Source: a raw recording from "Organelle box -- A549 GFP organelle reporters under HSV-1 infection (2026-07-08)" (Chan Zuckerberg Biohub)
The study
Live A549 human lung adenocarcinoma cells, each well carrying one GFP-tagged organelle marker, were left uninfected or given mCherry-tagged herpes simplex virus 1 (HSV-1) at MOI 3 and imaged on a spinning-disk confocal every 3 h. For this marker there are 32 infected fields (wells B4, C4) and 18 uninfected fields (A4, D4).

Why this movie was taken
It is one infected field from well B4, part of a collection following organelles, cell shape, nuclei and virus signal together; it was not chosen for what it shows. Top left: GFP-PEX3 (peroxisomes), a maximum projection that may not span the whole cell depth. Top right: label-free phase, reconstructed from brightfield, one plane. Bottom left: viral mCherry, which fills infected cells, one plane. Bottom right: Hoechst (DNA), one plane. Seven frames: 0, 3, 6, 9, 12, 15 and 18 h after virus addition; 0.351 µm per pixel. Fluorescence is reduced in size, with fixed contrast and gamma 0.7; the brightest parts can saturate. There is no added correction for bleaching, drift or focus. Cells can move, divide or detach unseen between frames. Fields of one well may overlap and are not independent replicates.

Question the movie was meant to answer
What, if anything, changes in the peroxisome marker, cell shape, nuclei and viral mCherry over 18 h after virus addition, and in which cells?

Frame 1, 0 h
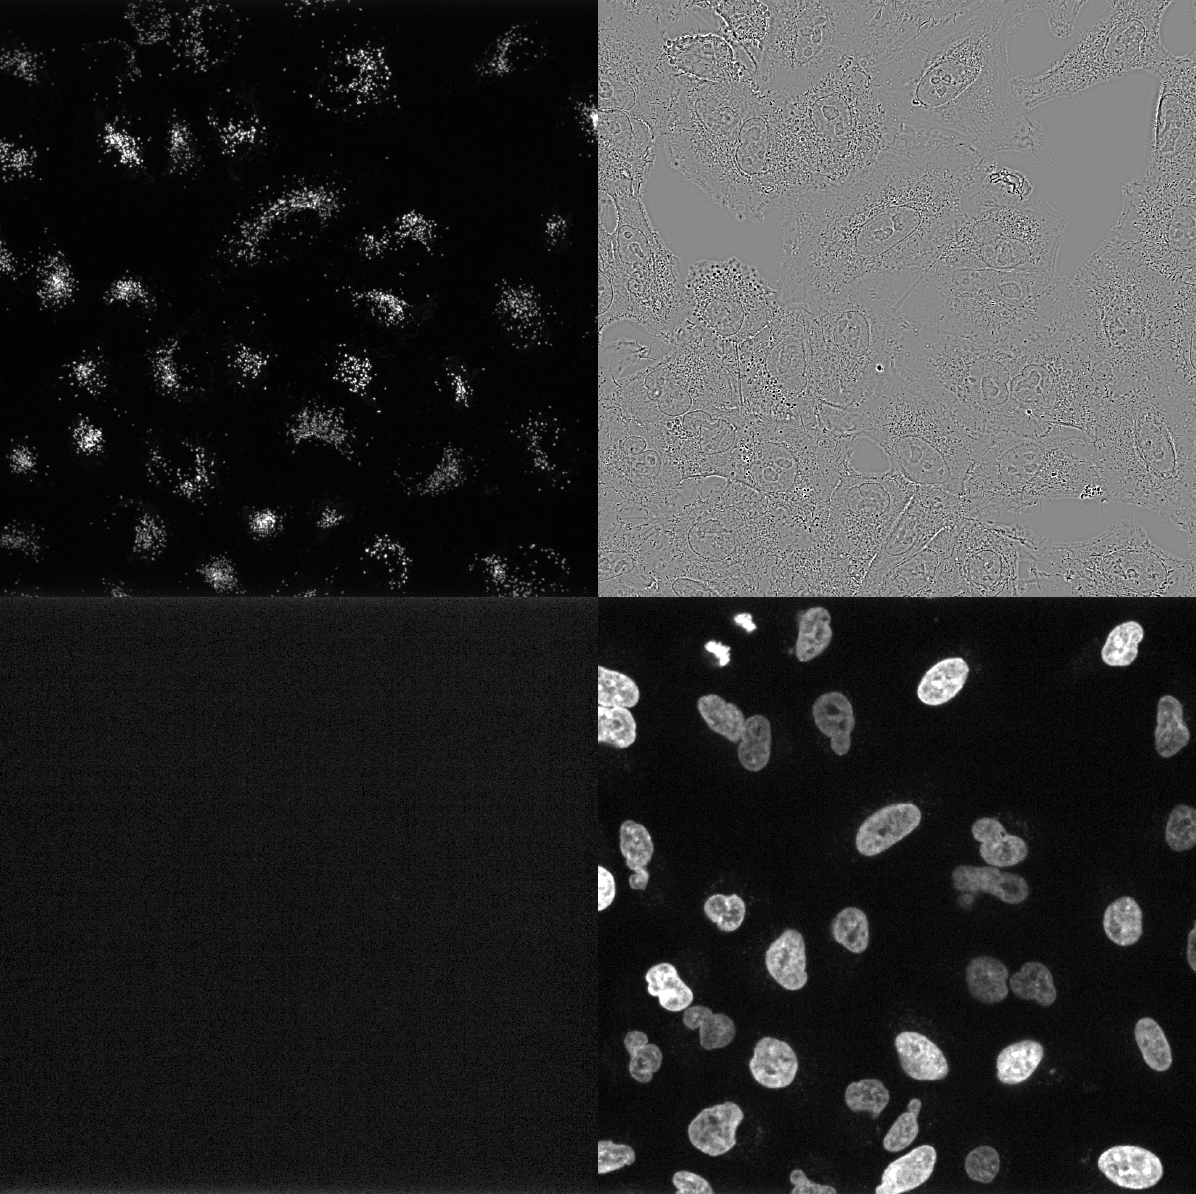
These A549 cells form a flat, nearly confluent epithelial-type sheet that is still growing and shows no sign yet of viral gene expression. Each cell carries GFP-PEX3, a peroxisomal membrane protein that helps insert other membrane proteins and build new peroxisomes. Peroxisomes oxidise very-long-chain fatty acids, handle peroxide and host the antiviral adaptor MAVS. Here they are separate puncta, mostly gathered beside the nucleus or curving around it, with scattered outliers; in other mammalian cells, microtubules and their motors set this arrangement. Brightness and spread already differ between cells, so later changes must be judged against each cell's own start.

HSV-1 capsids are known to travel along microtubules to nuclear pores and release DNA into the nucleus, where the virus transcribes, replicates and packages its genome. The experiment asks how this affects organelles, nuclei and adhesion. The mCherry signal is at background, as expected before the reporter has been made, so it cannot show which cells have taken up virus.

Most nuclei have textured chromatin with dark nucleolar gaps, and many are lobed, before infection could have reshaped them. Two compact chromatin masses in neighbouring rounded cells are probably sister sets in late division, with peroxisomes dispersed around them.

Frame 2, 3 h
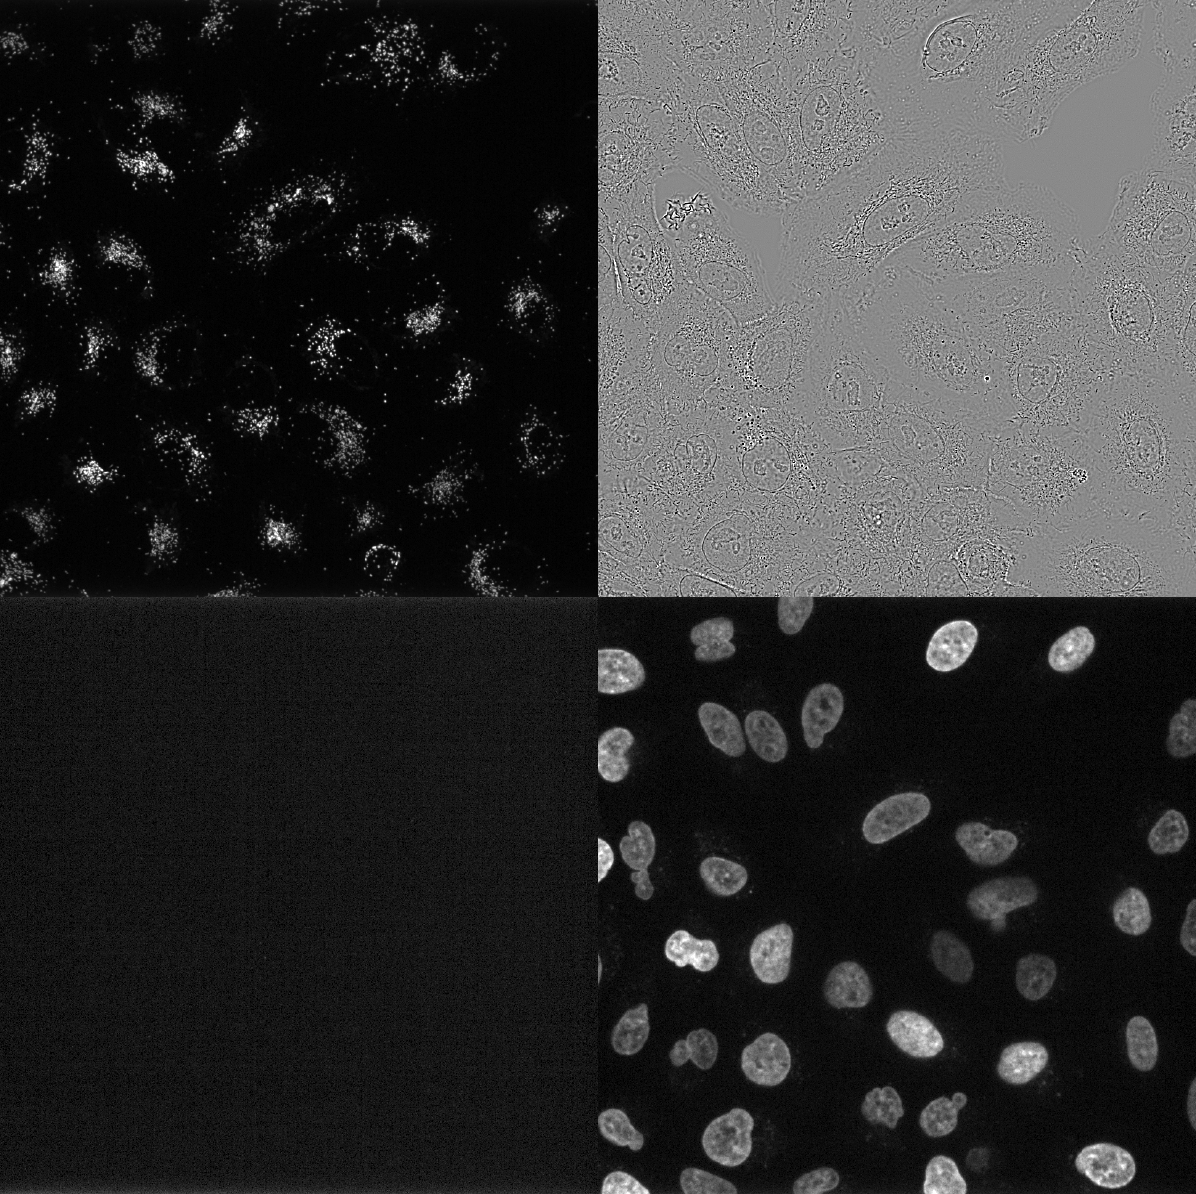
The cells remain in a pre-reporter stage: viral mCherry is still at background, so any infection under way has not produced detectable reporter. HSV-1 immediate-early genes are often active by now in other work, so a dark cell is not necessarily uninfected. The sheet is healthy and motile, as neighbours shift and spread into the cell-free gaps, narrowing the largest and nearly closing one near the lower edge.

The condensed chromatin pair is gone and the rounded cells have flattened, consistent with finishing mitosis, though I cannot match the daughters with confidence.

Many nuclei look smoother and more evenly stained, and some less lobed. Uninfected fields drift the same way over these 3 h, with dimmer Hoechst and smoother outlines, so settling, focus or dye fading explains this better than viral chromatin remodelling.

Peroxisomes remain discrete and mostly juxtanuclear, with no shared change in number or total PEX3 signal. Around the large central nucleus the arc now encloses more of it, and near the lower edge a ring tightens around a small, dim nucleus, probably in a cell that is rounding up.

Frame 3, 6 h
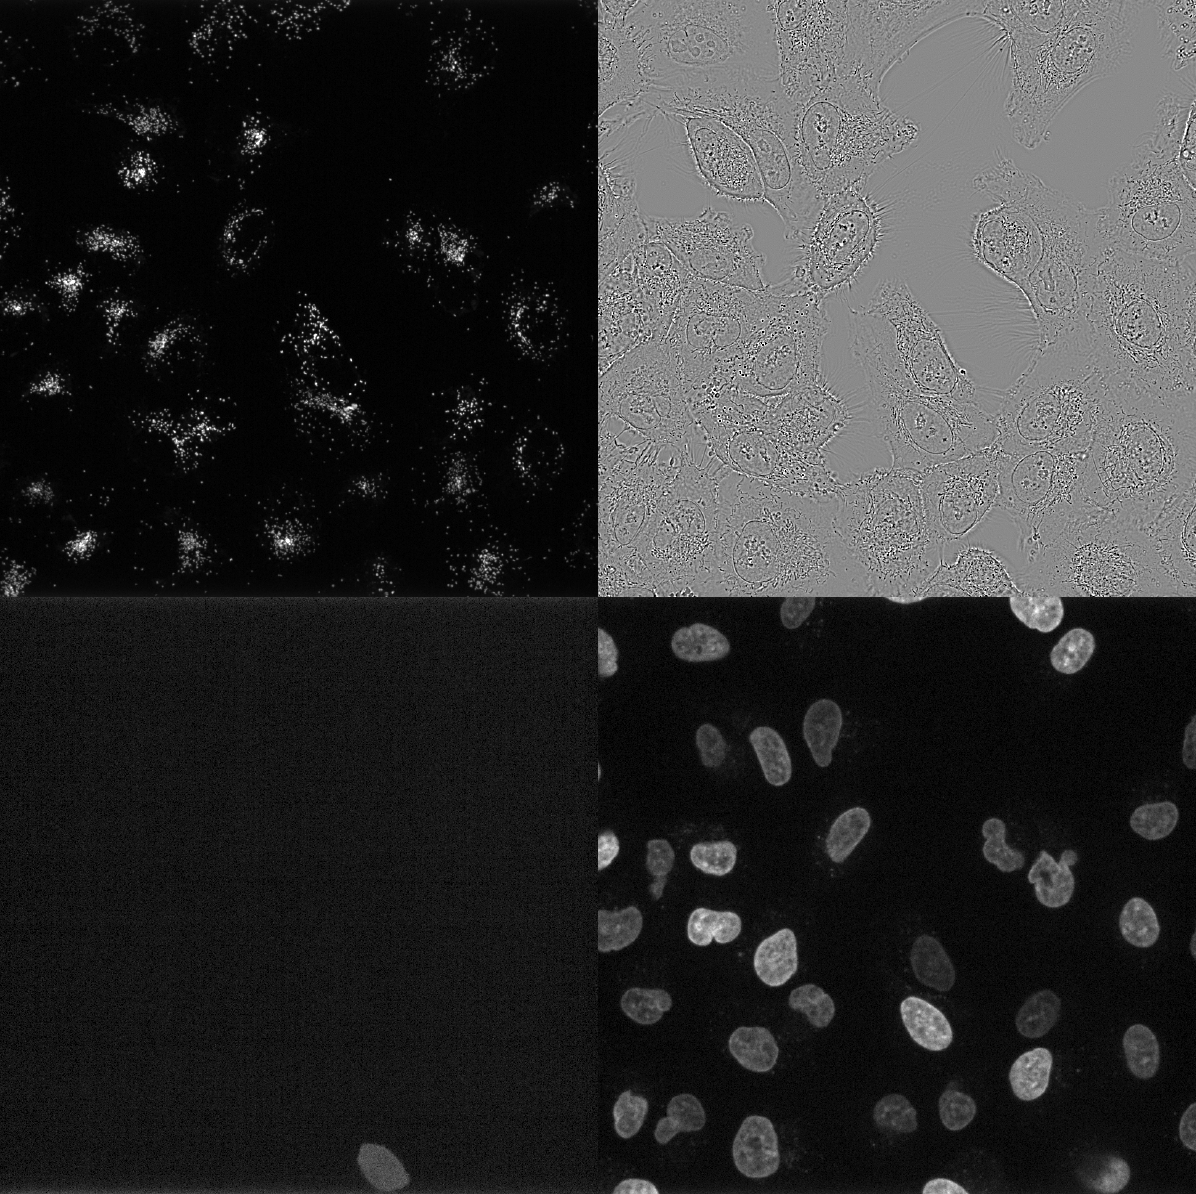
The sheet has switched from spreading to retracting: many cells pull in their margins, shrinking the covered area from about 96% to 89%, reopening and joining gaps and leaving fine retraction fibres where they were attached. Uninfected fields stay confluent or go on spreading over the same hours, which argues against handling or medium effects. HSV-1 is known to weaken adhesion and remodel actin, so early cytopathic effect is likely.

The peroxisome marker starts to fail here too. Total GFP-PEX3 falls by about a quarter with no drop in nuclear number, against a tenth or less in uninfected fields. Along the gap, the probable large central cell has narrowed, and its broad arc of peroxisomes is now a sparse ring with about a quarter of the earlier signal, so this is loss as well as gathering, unless a different cell now lies there. Two nuclei nearby are again notched and lobed, much as at 0 h.

The first viral mCherry appears in one cell at the lower edge, where the small dim nucleus lay at 3 h. It fills the outline of this rounded cell, whose nucleus is no longer in the Hoechst plane. Retracting cells remain mCherry-dark, so shape change may precede detectable reporter. Elsewhere, most peroxisomes remain discrete and juxtanuclear.

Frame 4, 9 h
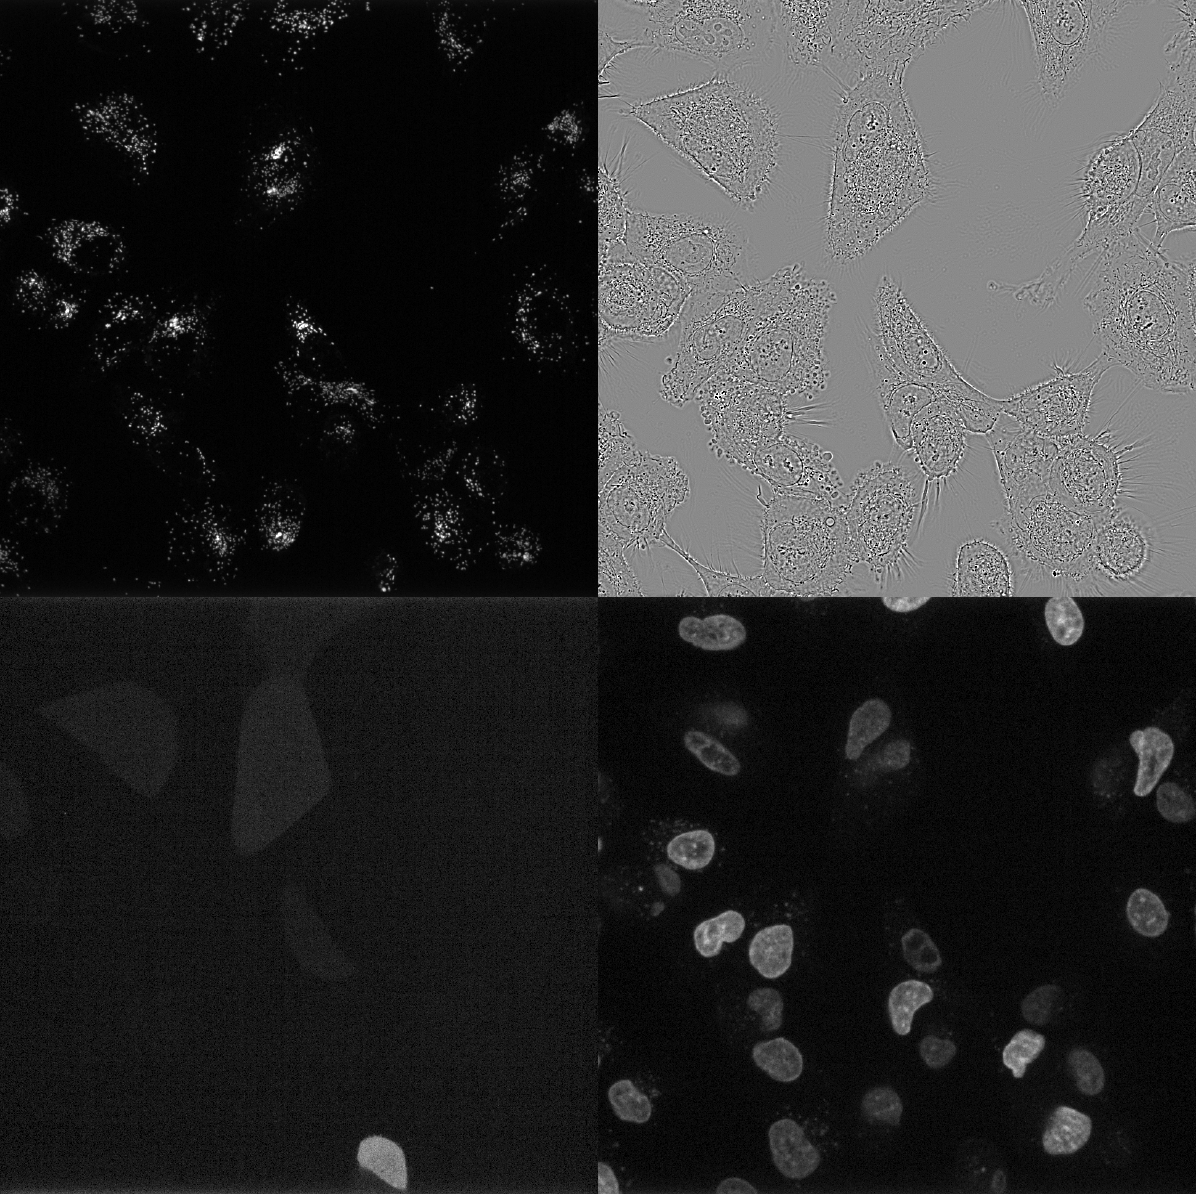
The infection has now reached reporter expression in several cells. The lower-edge cell is about twice as bright, and new, faint mCherry fills two large polygonal cells in the upper half, the cell above one of them at the upper edge, a spindle-shaped central cell and one at the left edge.

The spindle cell's nucleus, smooth and dim at 6 h, now has chromatin pushed to its rim around dark voids, as does one nucleus in the upper-left polygonal cell. Growing viral replication compartments displace host chromatin this way in other cells (PMC6832731), though no viral DNA label confirms it here.

Each polygonal cell appears to contain two nuclei under continuous mCherry. Two separately outlined cells lay at or near each place at 6 h, and the central cell's PEX3 signal roughly equals that of the two earlier cells together, so fusion of neighbours is more likely than an old binucleate cell. Close overlap remains possible.

Peroxisomes spread through one polygonal cell and form two bright clusters in the other, so their arrangement shows no common response. Total PEX3 signal nevertheless falls by about another quarter, partly because fewer cells remain, while uninfected fields hold steady. The sheet is breaking into islands, including mCherry-dark cells, and covers only about three quarters of the field.

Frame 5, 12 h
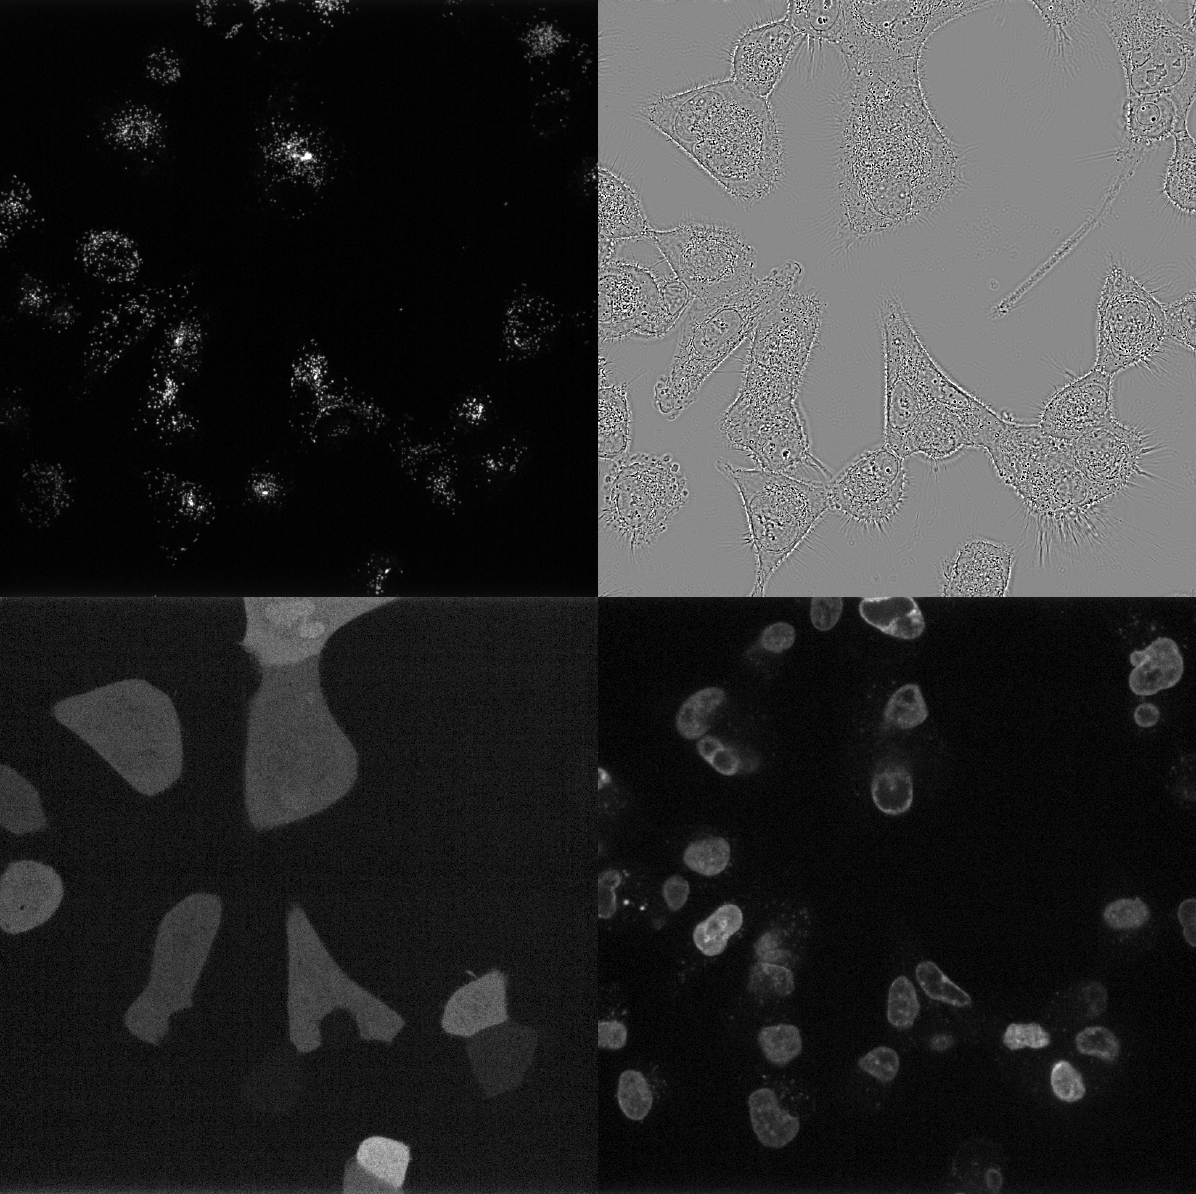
Viral gene expression has spread asynchronously: about a dozen cells or cell units now contain mCherry, and the earlier positives are brighter. One cell on the right went from background to strong signal in 3 h, so onset varies widely even though virus was added to all cells together, as reported for other HSV-1 infections (PMC5671993).

The upper-edge cell, no brighter than other faint positives at 9 h, has brightened more than tenfold. Its chromatin is pressed to the nuclear rim around large voids, and mCherry is brightest there, probably in enlarged viral replication compartments. Rim chromatin also appears in the central polygonal cell's lower nucleus and two nuclei under a now forked central mCherry territory. That fork extends the former spindle cell at even intensity, favouring fusion with a neighbour. A sharp mCherry step between the upper-edge and polygonal cells argues against free mixing there.

In the polygonal cell, two peroxisome clusters have become one between separated nuclei, perhaps around merged microtubule-organising centres. Most puncta elsewhere remain discrete but are fewer and dimmer: total PEX3 signal drops by about a fifth although nuclear number barely changes. The mCherry-dark areas lose most, so the loss does not track reporter. Retraction continues, including in mCherry-dark cells on the right, where a long tail remains, and an mCherry-dark lower-left cell begins to bleb.

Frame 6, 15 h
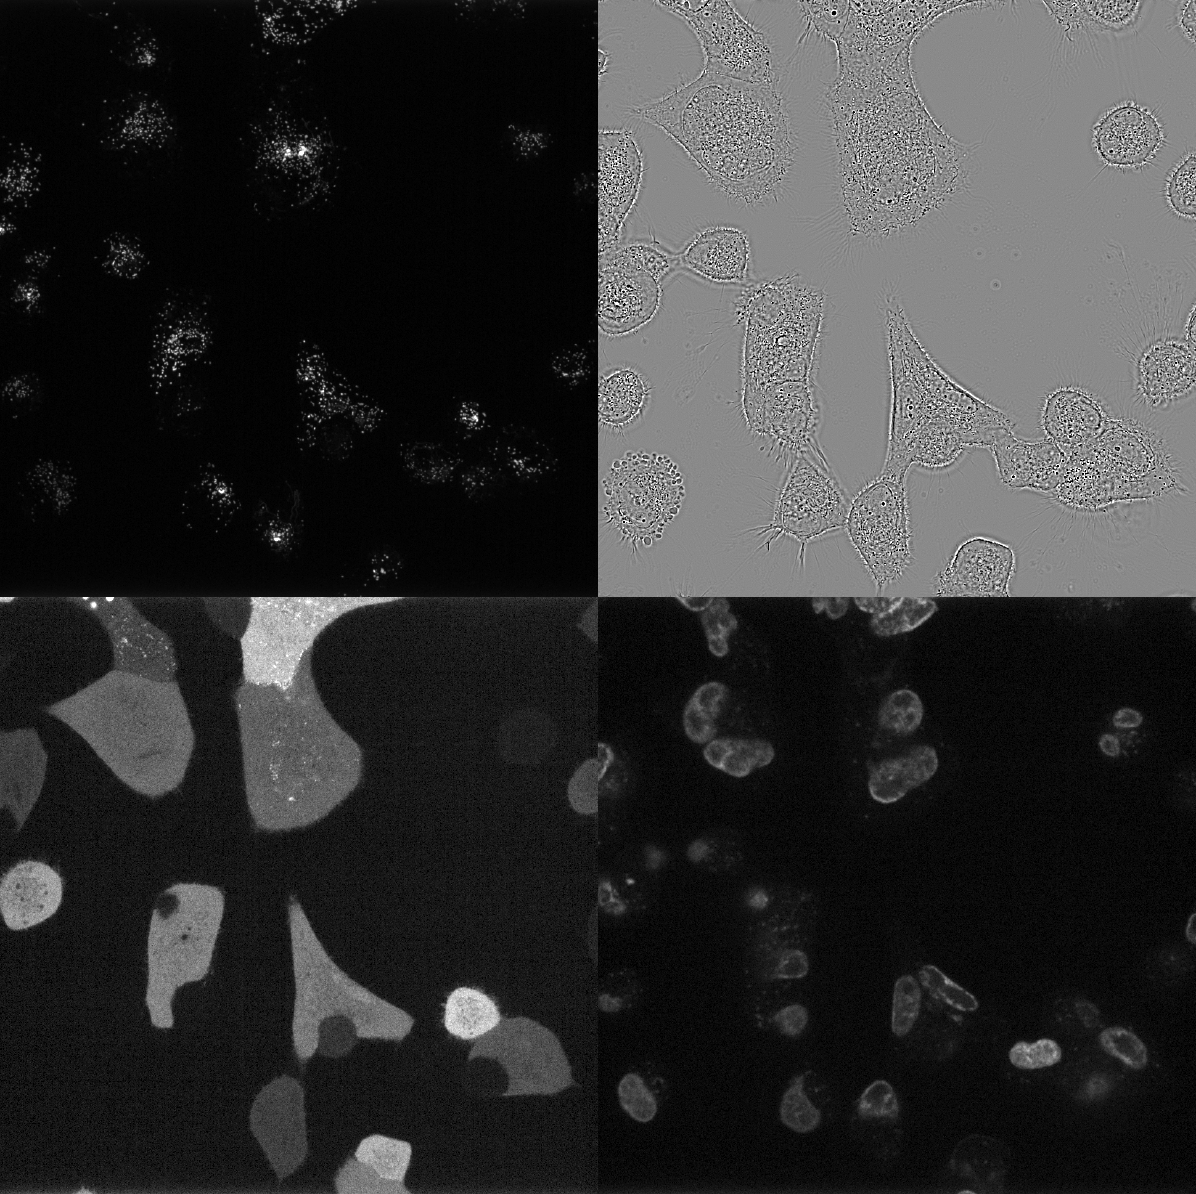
The infection is moving into later viral expression, and more cells are reaching it late. Most established positives have brightened strongly, though the first-positive lower-edge cell has levelled off. The lower-central cell, barely positive at 12 h, and the cell nestled in the fork's notch now fill with mCherry. The sharp borders at the notch and below the upper-edge cell show that contact alone does not mix cytoplasm.

mCherry puncta have appeared in the central polygonal cell and two upper-edge cells, possibly assembling viral protein or reporter in lysosomes. Rim chromatin now marks both nuclei of the upper-left polygonal cell, the lower-central cell and a positive cell at right, supporting spreading replication compartments.

More cells lose adhesion: the bright right-hand cell rounds up, and the long tail is gone. The mCherry-dark lower-left cell now blebs around its whole margin yet keeps its nucleus, so death or silent infection is possible.

Peroxisomes stay punctate, but total PEX3 signal falls by about another fifth, most steeply where cells are mCherry-dark, while the central polygonal cell holds its signal. Host shutoff, in which the viral vhs nuclease cuts cellular mRNA (PMC7925104), could starve the marker of replacement, but nothing here reports synthesis. That cell's single cluster is again several adjoining foci, so its merger was incomplete or reversible.

